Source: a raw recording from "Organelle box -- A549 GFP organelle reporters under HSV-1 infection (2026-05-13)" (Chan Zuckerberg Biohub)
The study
Live A549 human lung adenocarcinoma cells, each well carrying one GFP-tagged organelle marker, are left uninfected or infected with mCherry-tagged herpes simplex virus 1 at MOI 3 and imaged every 3 h on a spinning-disk confocal.

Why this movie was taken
It is one of 8 uninfected fields for this marker, collected for comparison with 15 infected fields from well B5. Fields of one well may overlap and are not independent replicates. Four panels show one field: top left, GFP-tagged RPL36 (ribosome marker), maximum projection that may not span the whole cell depth; top right, label-free phase reconstructed from brightfield, one plane; bottom left, the virus's mCherry channel, one plane, no virus added here; bottom right, Hoechst (DNA), one plane. There are 8 frames, at 0 to 21 h after virus was added to the infected wells; 0.352 µm per pixel. Cells can move, divide or detach unseen between frames. Fluorescence is reduced in size, with gamma 0.7 and fixed contrast; the brightest parts can saturate. No correction for bleaching, drift or focus was added.

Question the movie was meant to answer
Without virus, what do the RPL36 signal, the nuclei and the cells in this field look like over 21 h, and what, if anything, changes?

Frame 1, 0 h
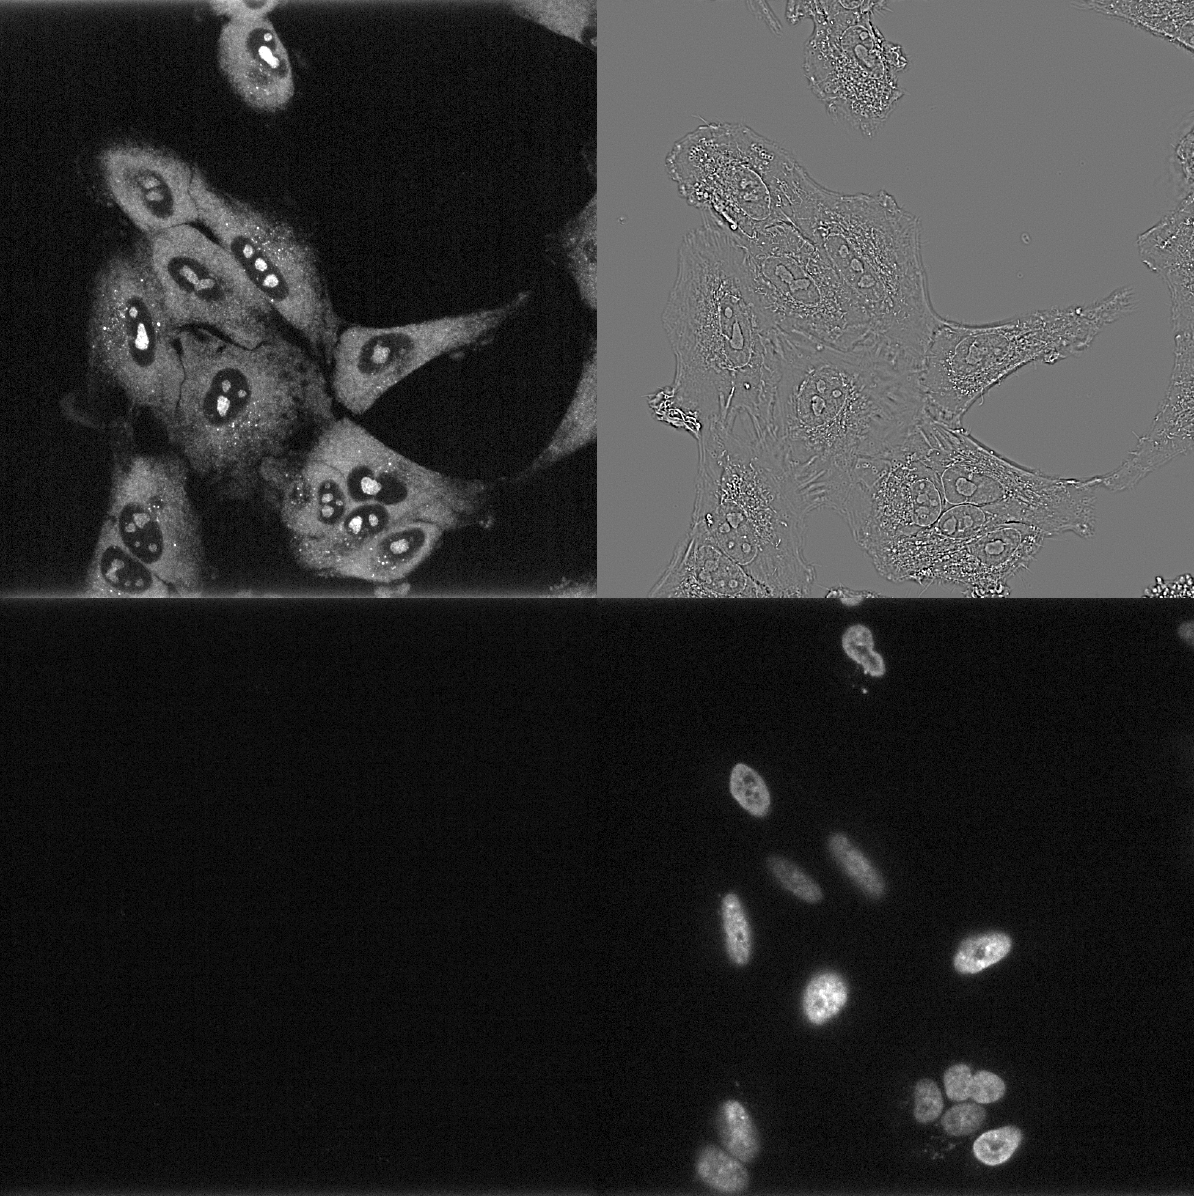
These A549 cells are making ribosomes, and GFP-tagged RPL36, a large-subunit protein, marks both ends of that pathway. From other work, RPL36 is made in the cytoplasm, imported into the nucleus and assembled with rRNA into pre-60S particles in nucleoli. These particles are then exported to mature and join translation. The tag fits that route here: one to several bright nucleoli stand out in a dark nucleoplasm, surrounded by a broad cytoplasmic pool. Hoechst-poor holes in several nuclei and dense bodies in the phase image mark the same nucleoli. Small cytoplasmic puncta are unexplained; they could be vesicles, tag aggregates or autofluorescence.

HSV-1 is known to reorganise nuclei and nucleoli and suppress host protein synthesis, so this well shows how the same structures behave over 21 h without virus. The mCherry channel is dark, as expected.

The cells are attached and spread in a loose island beside bare substrate, into which one extends a long process. All visible nuclei look interphase, with no condensed mitotic chromosomes. Yet a lobed nucleus near small DNA bodies, possibly micronuclei, and a tight cluster including a bilobed nucleus show that irregular nuclei exist without infection. Uneven Hoechst brightness may partly reflect the single focal plane.

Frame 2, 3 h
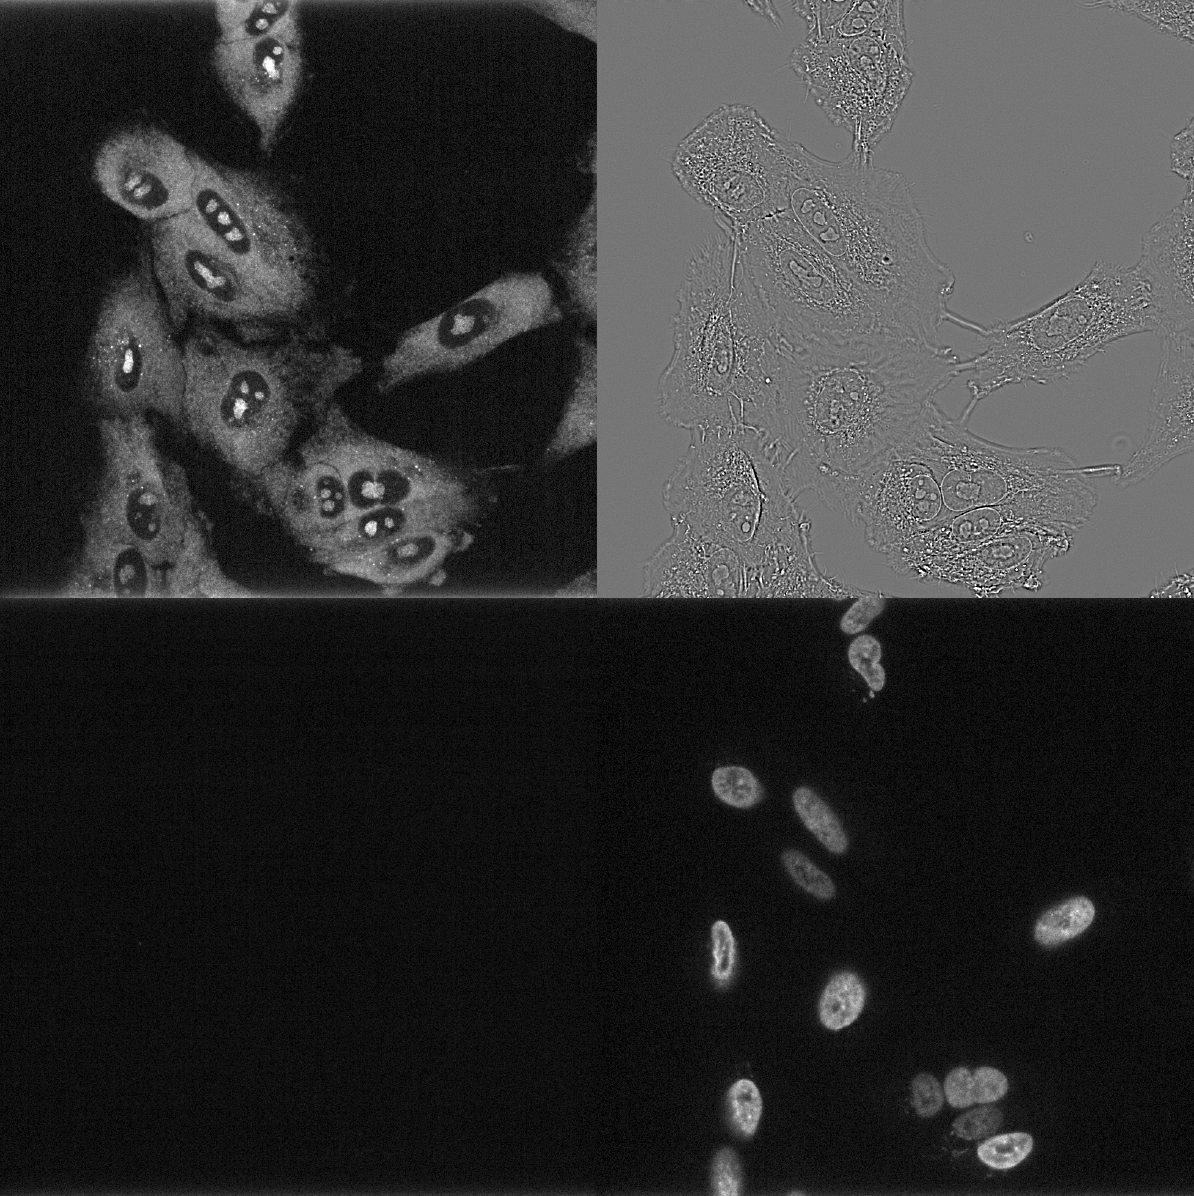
Without virus, the cells keep migrating and remodelling their contacts while their nucleoli stay RPL36-rich. The cell with the long process has left the island. Its nucleus moved about 31 µm in 3 h, along the axis of that process, and its body now nears the cell at the field's edge. The process therefore acted as a leading protrusion, probably driven by actin and new adhesions, with myosin contraction pulling in the rear. Thin strands between it and the island in phase are probably retraction fibres or remaining tethers. The neighbouring upper island cell, recognisable by three nucleoli in a row, shifted its nucleus about 21 µm the other way. Its thin, ribosome-poor sheet still faces the gap, as does one from the central cell. Loss of the departing cell's pull could explain this recoil, but independent movement would look the same.

Several nuclei keep recognisable nucleolar patterns. The leftmost island cell now shows one elongated nucleolus instead of a large and a small one; fusion or nuclear rotation could explain this. The bilobed nucleus persists, arguing against a brief late-mitotic stage. No mitotic figure is visible, and a second upper nucleus simply came into view.

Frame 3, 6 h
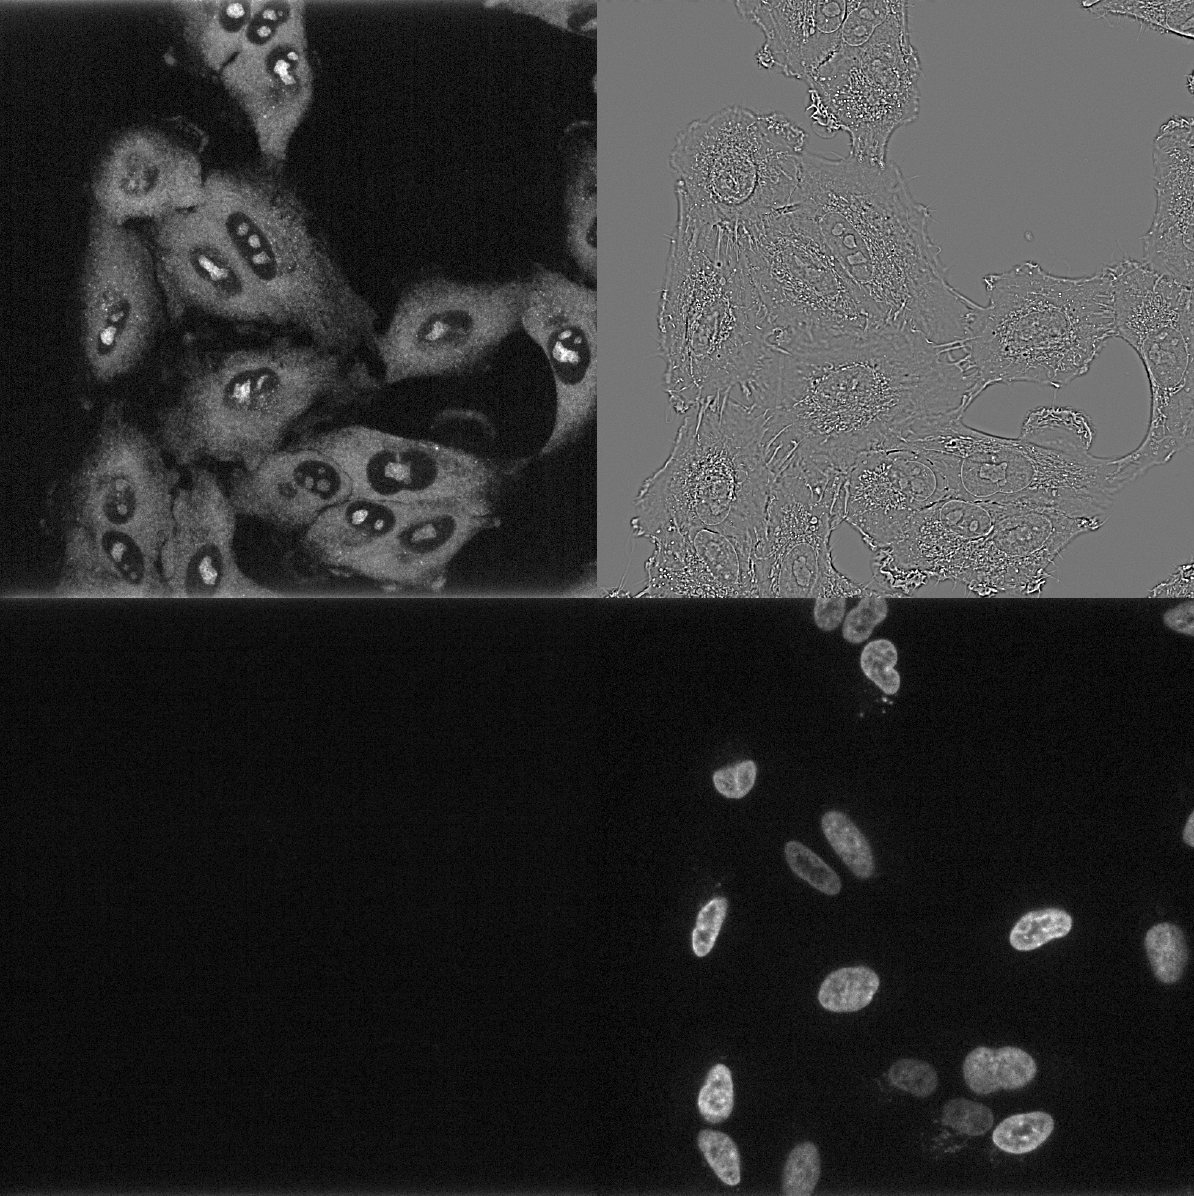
The migrating cell has stopped advancing and become part of a bridge between its old island and the cells at the field's edge. Its nucleus shifted only about 9 µm, back toward the island, and its body shortened and broadened. The upper island cell's sheet now reaches its rear, and a cell moving in from the edge touches its front. Contact inhibition of locomotion could explain the stall. In the enclosed gap, a granular-edged dome beside the lower cluster carries only faint RPL36 and no Hoechst nucleus. It is probably a ruffling, ribosome-poor lamella, though a cell fragment is possible.

Nucleoli stay RPL36-rich. The leftmost island cell again shows a large and a small nucleolus, favouring nuclear reorientation over lasting fusion. One nucleolus straddles the bilobed nucleus, supporting a single notched nucleus. The upper-left cell's nucleoli have dimmed and its nucleus looks folded; cell rounding or focus could explain this, since its DNA shows no mitotic condensation.

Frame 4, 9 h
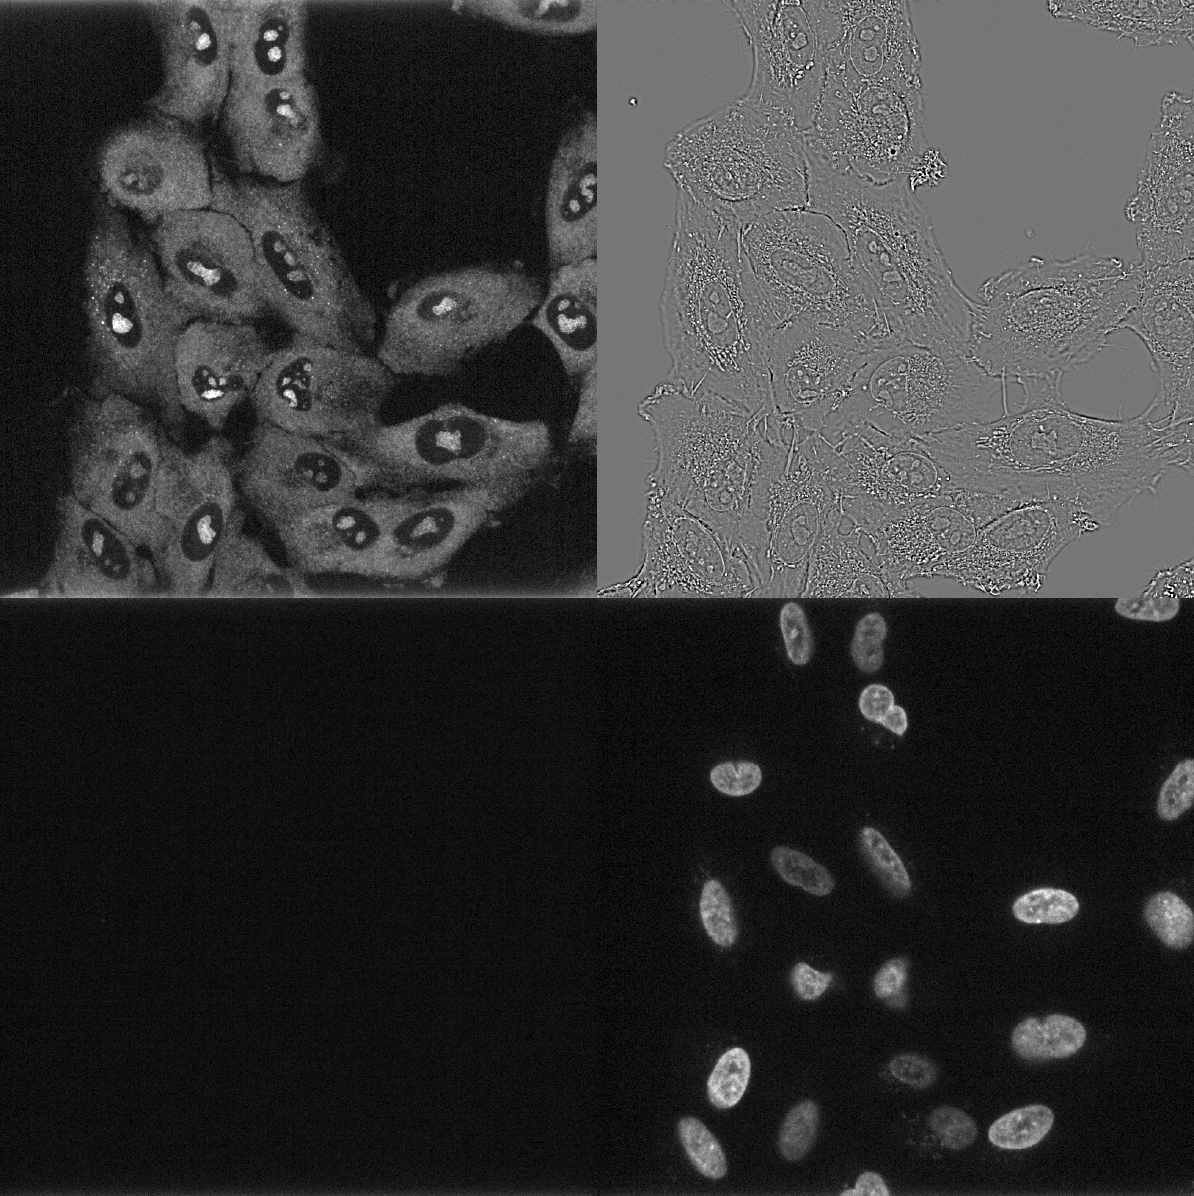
One cell has almost certainly divided, so the uninfected culture is still proliferating. Where the central cell held one large oval nucleus at 6 h, two cells now sit side by side, their smaller, irregular nuclei about 29 µm apart and a border between them. Mitosis itself fell between frames, but both cells have already respread. Each nucleus contains several RPL36-rich nucleoli, fitting early G1, when nucleoli are known to reform around rDNA clusters and later fuse. Pre-60S assembly has probably resumed in both.

The cell with the bilobed nucleus has moved about 21 µm toward the bridge, narrowing the gap, and the dome is gone. That favours a transient lamella, though a detached fragment remains possible. Upper cells have moved down against the island.

The upper-left cell's nucleoli remain dim and its notched nucleus is still interphase. RPL36 signal over its nucleoplasm has stayed raised since 6 h, so a thicker cell with more overlying cytoplasm could be veiling the nucleoli. The upper lobed nucleus is now more deeply constricted, with DNA bodies still nearby, so its abnormal shape persists without virus.

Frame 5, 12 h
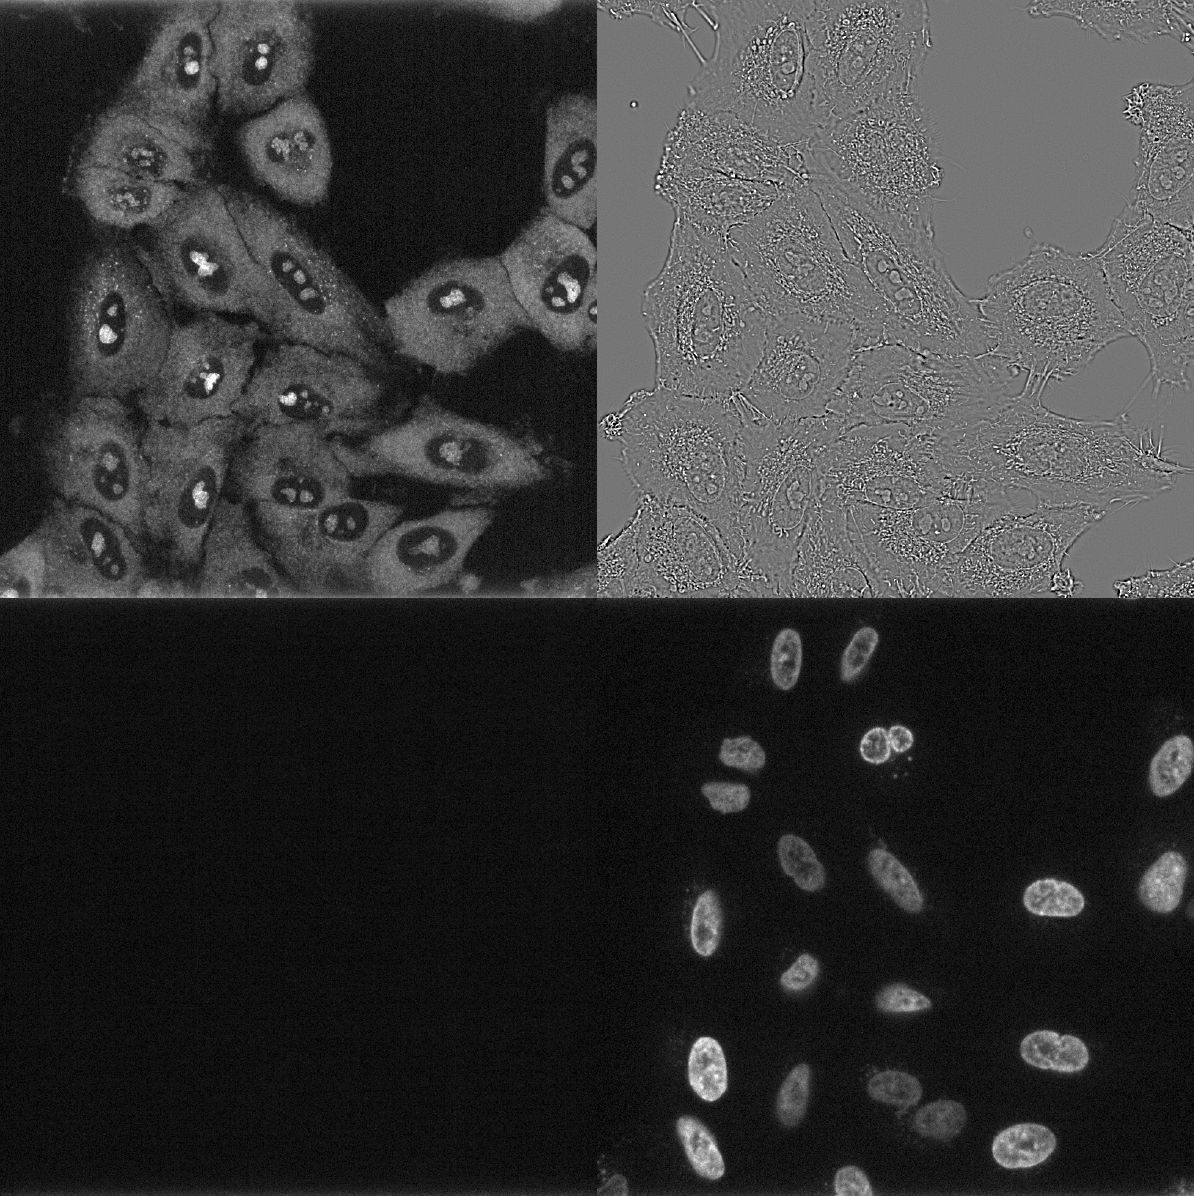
A second cell, the upper-left one with dim nucleoli, has almost certainly divided. Its single notched nucleus is now two smaller, angular nuclei about 16 µm apart, with a cell border between them. Mitosis again fell between frames. The dimming since 6 h seems too early for prophase nucleolar disassembly; a thicker G2 cell with more out-of-focus or overlying cytoplasm could explain it. The daughters' nucleoli are granular and still dim, fitting recent reassembly. The first daughter pair stays RPL36-rich and has moved apart to about 37 µm.

The lower bridge cell has lost its contact at the field's edge, leaving fibres at its tip and opening the formerly enclosed gap, while the upper bridge holds.

The upper lobed nucleus now appears as two round, rim-bright lobes in a compact cell. Its nucleoli have become granular, and their peak RPL36 signal has dropped by nearly half since 9 h. Early prophase could do this, but so could more overlying cytoplasm or focus, and chromatin at the envelope could give the rims; neither mitosis nor apoptosis is established.

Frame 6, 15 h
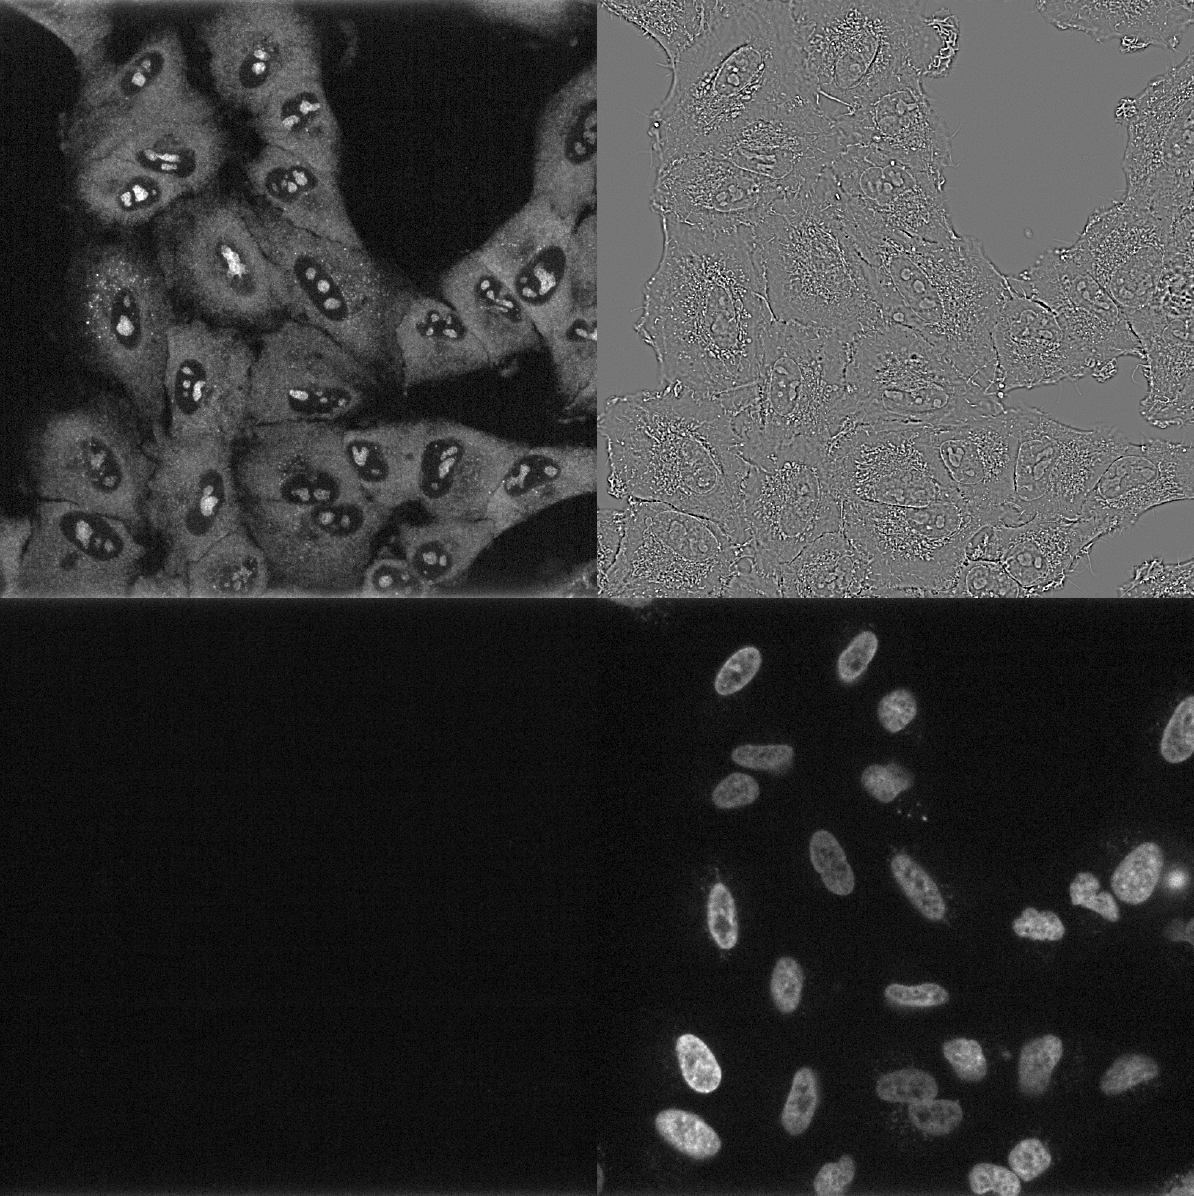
Proliferation has peaked so far: probably four cells have divided in 3 h, none caught in mitosis. The upper lobed nucleus is replaced by two nuclei about 25 µm apart, and the upper bridge cell's by two lumpy ones about 22 µm apart with a border between the cells. A large nucleus at the bottom gives way to two smaller ones. The lower bridge cell's single nucleus gives way to a row of three. Division plus a cell from the field's edge fits best: all three together carry about 1.5 times the mother's Hoechst signal, whereas any two carry about 0.9–1.1 times, as other daughter pairs do. Single-plane signal is only rough, so a tripolar mitosis is not excluded.

The rim-bright DNA at 12 h in several of these nuclei may have been early condensation, though non-dividing cells show rims too. DNA bodies still sit beside one upper nucleus, so an abnormal nucleus did not block division.

RPL36 marks several nucleoli in each new nucleus, and the upper-left daughters' nucleolar peaks are about twice as bright, supporting postmitotic reassembly. The lower bridge again reaches the edge. A blurred, compact DNA body at the right could be a rounded mitotic or dying cell. mCherry stays dark.

